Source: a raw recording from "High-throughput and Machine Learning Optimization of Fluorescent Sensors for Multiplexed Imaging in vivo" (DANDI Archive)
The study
The project optimizes genetically encoded fluorescent sensors and asks how well they report neuronal activity in vivo. Neurons in the primary visual cortex of living mice expressed one green (eGCaMP2+ or jGCaMP7s) or red (jRGECO1a or jRCaMP1b) calcium indicator. Several fields per mouse were filmed by two-photon microscopy.

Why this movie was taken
It is one of many recordings in the collection, not chosen for what it shows, and may be uneventful. Mouse C3 (age 90 days, sex unknown; "Control" in the file identifier), site 2, field 1, expresses jRCaMP1b, a red indicator that brightens as calcium rises with firing; excitation 1100 nm. Drifting gratings were shown, but their times and directions are not in the file. Left: fluorescence, gray, fixed contrast. Right: dF/F of the same field against each pixel's 25th percentile, black -2.9% to white +13.6%, with extra smoothing and a 3-frame running mean; its fine flickering grain is noise. 150 frames, 0-59.6 s, 0.4 s apart, each averaging 12 raw frames (30 per s); an excerpt of raw frames 7685-9484 of 9640. Averaging limits fast events. Scale and depth not given; no motion or bleaching correction stated.

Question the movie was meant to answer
Does jRCaMP1b fluorescence in this field change during grating stimulation, and if so where and when?

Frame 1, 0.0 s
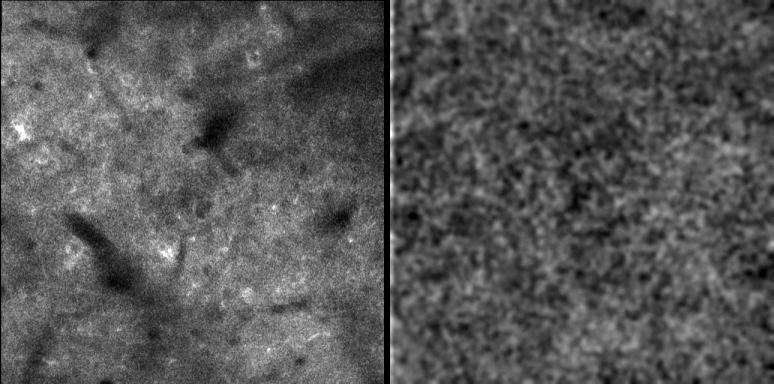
This is a patch of living mouse visual cortex in which neurons make jRCaMP1b, a sensor that brightens when calcium binds its calmodulin domain. Spikes open voltage-gated calcium channels in the soma, dendrites and axon terminals, and pumps and exchangers then clear the calcium. In mouse visual cortex this sensor's signal halves in about 0.5 s after a grating ends (PMC4846379), so sustained responses should survive the 0.4 s averaging better than single spikes. Drifting gratings normally drive subsets of neurons tuned to their orientation, and the recording asks whether that drive shows up here.

Most of the signal comes from neuropil, the felt of fine axons and dendrites, which fills the field as a diffuse glow. Several cell bodies stand out from it, some as rings because an export signal keeps the sensor out of the nucleus (PMC4846379), along with small bright puncta and a short thin neurite near the lower edge. Blood vessels, which lack sensor, leave dark bars and blotches, probably including shadows from vessels above.

At this moment no single neuron is detectably active: the dF/F map has only fine grain, with no hot spot matching a soma or process. The neuropil, however, sits about 2% dF/F above its baseline, slightly more in the lower right tissue, so its axons and dendrites may already hold some extra calcium.

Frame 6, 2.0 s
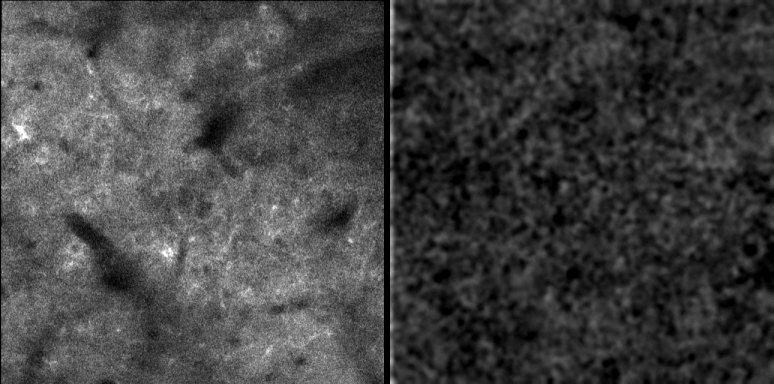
The neuropil dims across the whole field over these two seconds, by about 2.5% dF/F. The fall is steepest in the first second or so and then levels off, and the tissue toward the right side stays very slightly paler a little longer. No soma, punctum or neurite stands out as active.

One reading is that many axons and dendrites had been active together before the excerpt, perhaps during a grating, and that pumps and exchangers are now clearing their calcium while it unbinds from jRCaMP1b. The time course suits this sensor's decay.

A drop shared so evenly could also come from laser drift, though bleaching this late in the recording should be slower. Fine processes, including the neurite near the lower edge, keep their contrast, so nothing points to a focus change. A repeated rise and fall would favour neural activity.

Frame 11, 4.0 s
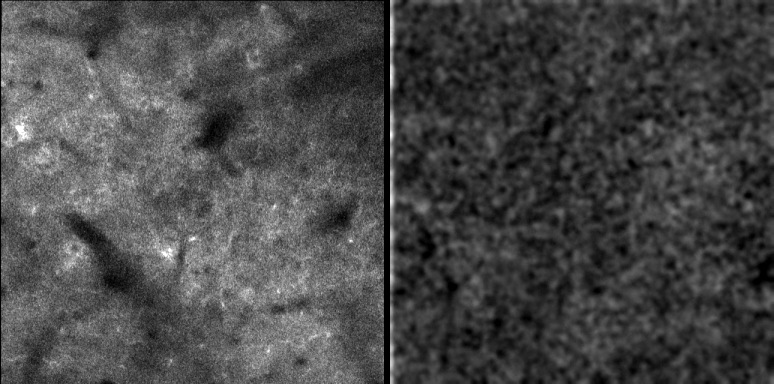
The neuropil stops dimming and recovers very slightly, by a little under one percent dF/F. From about 2.8 s the tissue is a little paler, more so on the right-hand side, but the rise barely exceeds the grain. No soma shows a clear hot spot, so no neuron is detectably firing in a burst large enough for jRCaMP1b to report.

Axons and dendrites may be carrying slightly more calcium, as weak visual drive or a shift in arousal could cause, but one small, unfocused rise cannot separate this from a drift in laser power.

The tissue keeps its position and its fine processes keep their contrast, so the same neurites are still being sampled and a change of focal plane is not needed to explain the dimming. The lull after the opening fall is what cleared calcium would leave.

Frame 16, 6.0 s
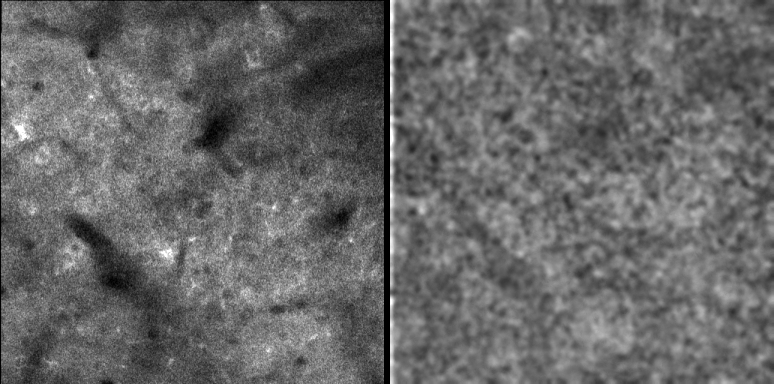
The neuropil brightens across the whole field, by about 4% dF/F. The rise begins by 4.4 s, with the tissue right of centre very slightly ahead, is steepest until about 5.2 s and then levels off. A small soma-sized spot near the left margin brightens with it, about 3% above its surroundings, but only just clears the noise. Most activity is therefore spread through many axons and dendrites, as grating drive or a change in arousal could produce. In other work moving gratings strongly modulate the neuropil of this cortex (PMC5519560), and a climb lasting about a second suits the summing of calcium entry by jRCaMP1b.

The large vessels emerge as faint darker patches in the dF/F map, but the map damps dim regions, so this does not identify the source. Cell bodies are more telling: a well-labelled soma beside the bright cell at the left margin gains only about half as much as the neuropil around it. A change in laser power would scale both alike, so this favours calcium.

Fine processes keep their contrast through the rise, so focus is not a serious rival.

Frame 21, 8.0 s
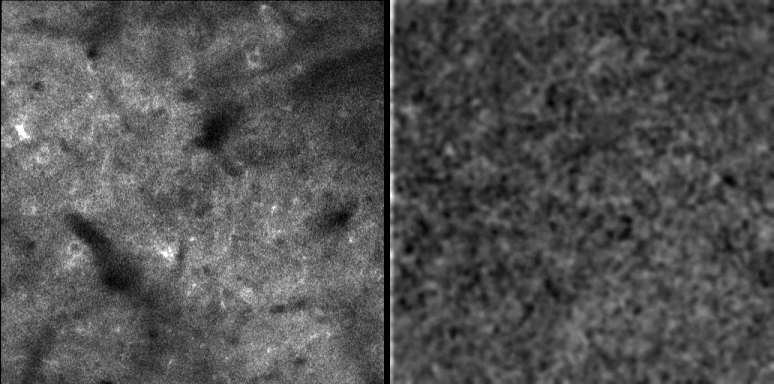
The neuropil gives back more than half of the previous rise, dimming by about 2.5% dF/F across the field, while the ring-shaped soma in the upper tissue stays up. The neuropil's fall is slight until 6.4 s, runs mainly from 6.8 to 7.6 s and is not finished by 8.0 s, with the lower right tissue staying paler longest. The ring-shaped cell, by contrast, stands out most near 7.2 s, about 3.5% above its surroundings. That is weak, but it lies on a soma and lasts over a second, so this neuron probably fired a little later than the bulk of the neuropil.

The tissue has now gone through a rise, a short plateau and most of a fall, resembling the opening decline. If axons and dendrites were driven together, pumps and exchangers would now be clearing calcium as it leaves jRCaMP1b. A grating response is possible, but without stimulus times, so is a passing change in arousal.

A soma that holds its signal while the neuropil around it dims argues against laser power, and fine processes keep their contrast, which leaves little room for focus.

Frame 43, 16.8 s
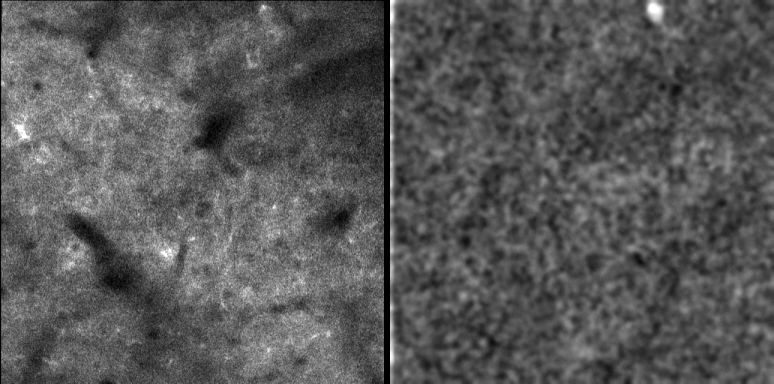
Two neurons and the surrounding neuropil now become active together, the first strong cell-specific response here. The neuropil sinks to its baseline by 9.6 s and stays there until about 12.4 s. By 14.0 s it has brightened by roughly 6% dF/F, and two compact hot spots, near the 13.6% display limit, lie on the ring-shaped soma in the upper tissue and the small bright cell body at the upper edge. Both probably fired bursts that opened their calcium channels. Several other somata join weakly, including one beside the bright cell at the left margin and one between the central vessel and the central bright cell.

The neuropil fades slowly after 14.4 s and the ring-shaped cell drops from 15.2 s, merging with its surroundings by 16.8 s. The edge cell instead climbs again from 16.0 s to its highest level near 16.4 s. Slow calcium clearance cannot make a signal rise, so that cell probably fired a second bout as its neighbour fell silent.

Neither hot spot has the dark partner that a sideways shift would leave, so calcium is the best explanation. This rise follows the first by 8.0 s, which fits repeated gratings, but two cycles cannot establish stimulus locking.

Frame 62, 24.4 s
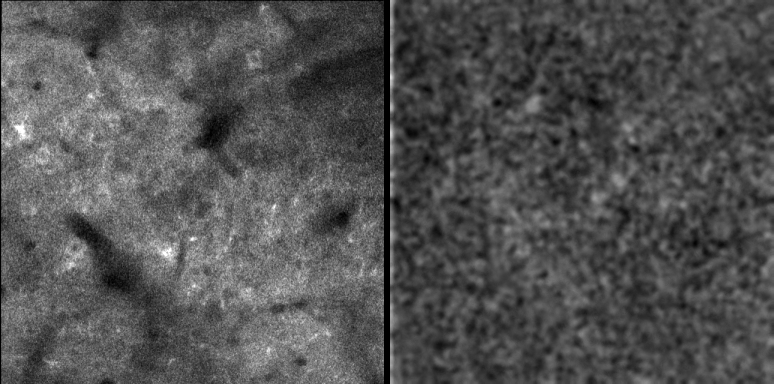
A third wave of activity passes through the neuropil, this time with a different set of active cells. The upper-edge cell is back near baseline by about 18.8 s, so its longer response was still brief, and the neuropil reaches its low at 19.6-20.0 s. The neuropil then climbs to a peak near 21.6 s, about 4% above that low, and is mostly back down by 23.2 s.

At the peak, a compact site on a dim soma in the upper tissue, already active at 20.8 s, is brightest, with weaker sites on a soma left of the central vessel, just right of that vessel and below the central bright cell. The ring-shaped and upper-edge cells stay nearly quiet, as expected if successive gratings recruit differently tuned neurons.

Peaks now recur roughly every 8 s, strengthening the case for repeated visual drive. The fall, halving in under a second, is well within the reach of jRCaMP1b, whose signal halves in about 0.5 s after gratings in this cortex (PMC4846379). By 24.4 s the neuropil has risen again by just under 1% and the soma left of the central vessel brightens with it, a small second event about 3 s after the peak.

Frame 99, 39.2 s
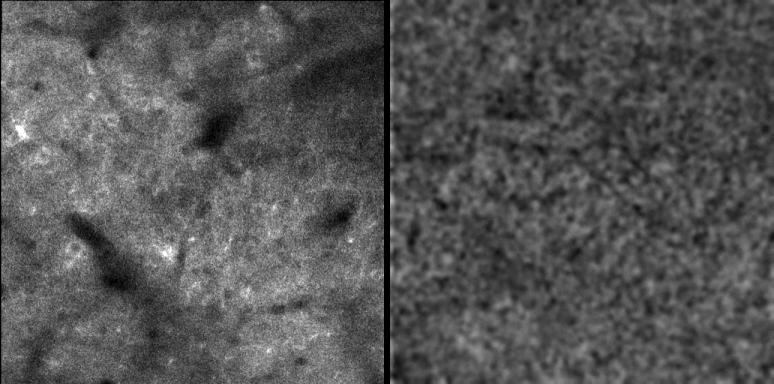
Two more waves of activity reach the neuropil, and the ring-shaped neuron responds twice during the first of them. The neuropil reaches its low near 26.8 s. A small site below the central bright cell lights up from 28.4 s, just ahead of the neuropil, which peaks near 30.0 s about 5% above its low. The ring cell is bright at 29.6-30.0 s, dips by 30.8 s and is bright again at 32.0 s, when a ring-shaped soma in the upper left tissue joins it. Both have nearly faded by 33.6 s. Two peaks in one soma suggest two bouts of firing. Returning after a nearly silent wave fits selective recruitment, but the upper-edge cell stays quiet, so the ensemble varies.

At 34.4-35.2 s a soma near the left margin lights up while the neuropil is low, and it has dropped by half by 36.0 s. Laser drift cannot explain this local signal. It is probably a neuron firing spontaneously or outside the shared drive.

The neuropil then rises about 4% by 37.2 s, with no strong somatic partner, and has fallen only about half way by 39.2 s. The roughly 8 s rhythm persists, supporting grating drive.

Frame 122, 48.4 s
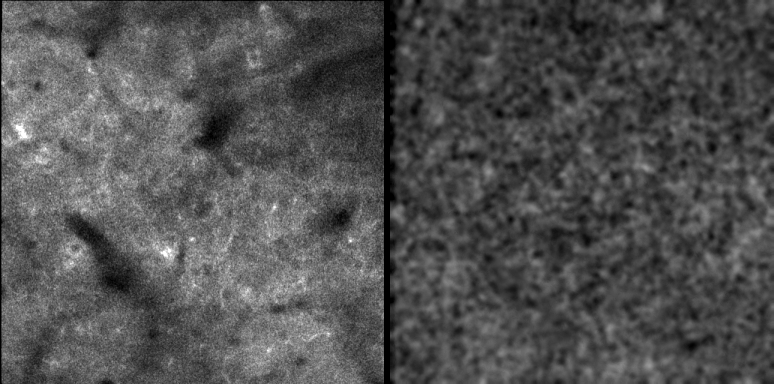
Another wave rises out of a quiet spell, and it recruits neurons in two overlapping groups. The neuropil sinks to its low near 42.4 s, stays low at 44.0 s, then brightens by roughly 5% dF/F to a peak at 45.6 s. At that peak the ring-shaped cell lights up again with the upper-edge cell, more weakly, beside it. This pairing was last seen in the 14 s wave, so the two may share a stimulus preference.

A soma between the central vessel and the central bright cell is already bright at 45.6 s and strongest at 46.4 s. As the ring cell drops to about half by 46.8 s, other sites lead: the margin of the round cell beside the large lower vessel, and one near the lower edge that peaks last. The soma beside the left bright cell brightens too. These weaker members also brightened faintly in the 14 s wave. Their signals are still climbing as the ring cell falls, so later firing explains the delay better than slow calcium clearance. By 48.4 s they have mostly faded and the neuropil is mostly back down.

The tissue itself holds still, so displacement cannot explain these transient spots. The 8 s spacing from the 37 s peak further supports repeated grating drive.

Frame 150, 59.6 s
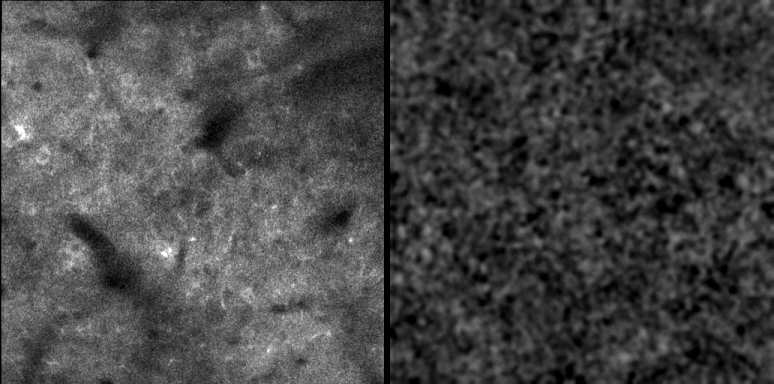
A further wave crosses the neuropil, and this time it recruits an ensemble resembling that of the 22 s wave. The neuropil is low from about 50 s to 51.6 s, brightens by about 4% dF/F to a peak near 53.6 s, stays partly raised through 56.0 s and is low again by 57.6 s. At the peak, compact sites light up on a dim soma in the upper tissue, just right of the central vessel and below the central bright cell, with a weaker one left of that vessel. The upper-edge and ring-shaped cells do not join them.

The site below the central bright cell fades, then recovers modestly as a short streak at 55.6-56.4 s, together with a small second rise of the neuropil. A renewed bout of firing, perhaps in a dendrite, fits better than slow clearance alone.

The 22 s pattern returns after about 32 s, as the ring-and-edge pairing of 14 s did at 45 s, and the weaker patterns of 6 s and 37 s also resemble each other. Waves that are not four apart are on average unrelated. A repeating stimulus sequence explains this most simply, so a grating response is very likely, although the stimulus log is not here to prove it.

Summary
Neurons in this patch of visual cortex carry jRCaMP1b, which brightens as spikes admit calcium and fades as pumps and exchangers remove it and the sensor unbinds. Most signal comes from neuropil, the mixed axons and dendrites around many dim, ring-shaped somata.

After an opening decline, the neuropil rose and fell in seven waves, peaking near 6, 14, 22, 30, 37, 45 and 54 s, by roughly 4-6% dF/F. Different somata joined different waves. The ring-shaped cell responded weakly near 7 s and strongly near 14, 29-33 and 45 s, with the upper-edge cell beside it at 14 s and, more weakly, at 45 s. Another set of sites lit up near 22 s and, in similar form, near 54 s. A soma near the left margin was active between waves at 34-35 s, and perhaps weakly in the first wave. The tissue stayed in register and in focus throughout.

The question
The movie answers most of it. jRCaMP1b fluorescence clearly changes: it rises across the neuropil every 8 s and, more strongly, in single somata up to the display limit. The clearest evidence is the 14 s wave, the upper-edge cell still bright at 16.8 s, and the ring-shaped cell's repeated responses, against the quiet maps at 4.0 and 59.6 s. Somata that rise more or less than the neuropil around them, with steady position and focus, favour calcium over laser or motion. Vessels do not help decide, because their weaker dF/F is largely a result of how the map treats dim regions.

Grating drive is very likely. The published protocol for this sensor uses 4 s of blank and 4 s of grating in eight directions, five times each, lasting 320 s (PMC4846379), and this recording lasts 321 s. If it was used and began with the recording, each wave starts just after a grating would appear. In three other recordings of this mouse the neuropil also rises about 4-5 s into the same 8 s clock. Without the stimulus log, tuning cannot be shown.

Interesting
1. Ensembles recurred after 32 s: waves 2 and 6 (ring and edge cells), 3 and 7, and more faintly 1 and 5, while other pairs were on average unrelated. The same four-step similarity appears in three other recordings of this mouse. If eight directions advanced in 45° steps, waves four apart would be opposite directions of one orientation, so these cells would be orientation-selective. The ring cell's strong response on waves 2, 4 and 6 would then make it less selective than the edge cell. The order is a guess; the stimulus log would test it.

2. Some cells had a second bout about 4 s after the wave began: the edge cell climbed again at 16.0-16.4 s, the ring cell peaked a second time at 32 s with a soma in the upper left tissue, and the neuropil made small second rises near 24, 40, 48 and 56 s. These fall close to where a 4 s grating would end, so they may be responses to its disappearance. I have moderate confidence. The unaveraged 30 Hz frames aligned to the log would test it.

3. The left-margin soma lit up between waves at 34-35 s, when the screen would have been blank. Spontaneous firing is plausible, but this happened only once so clearly. Recording locomotion and pupil size, with blank trials, would separate internal state from visual drive.

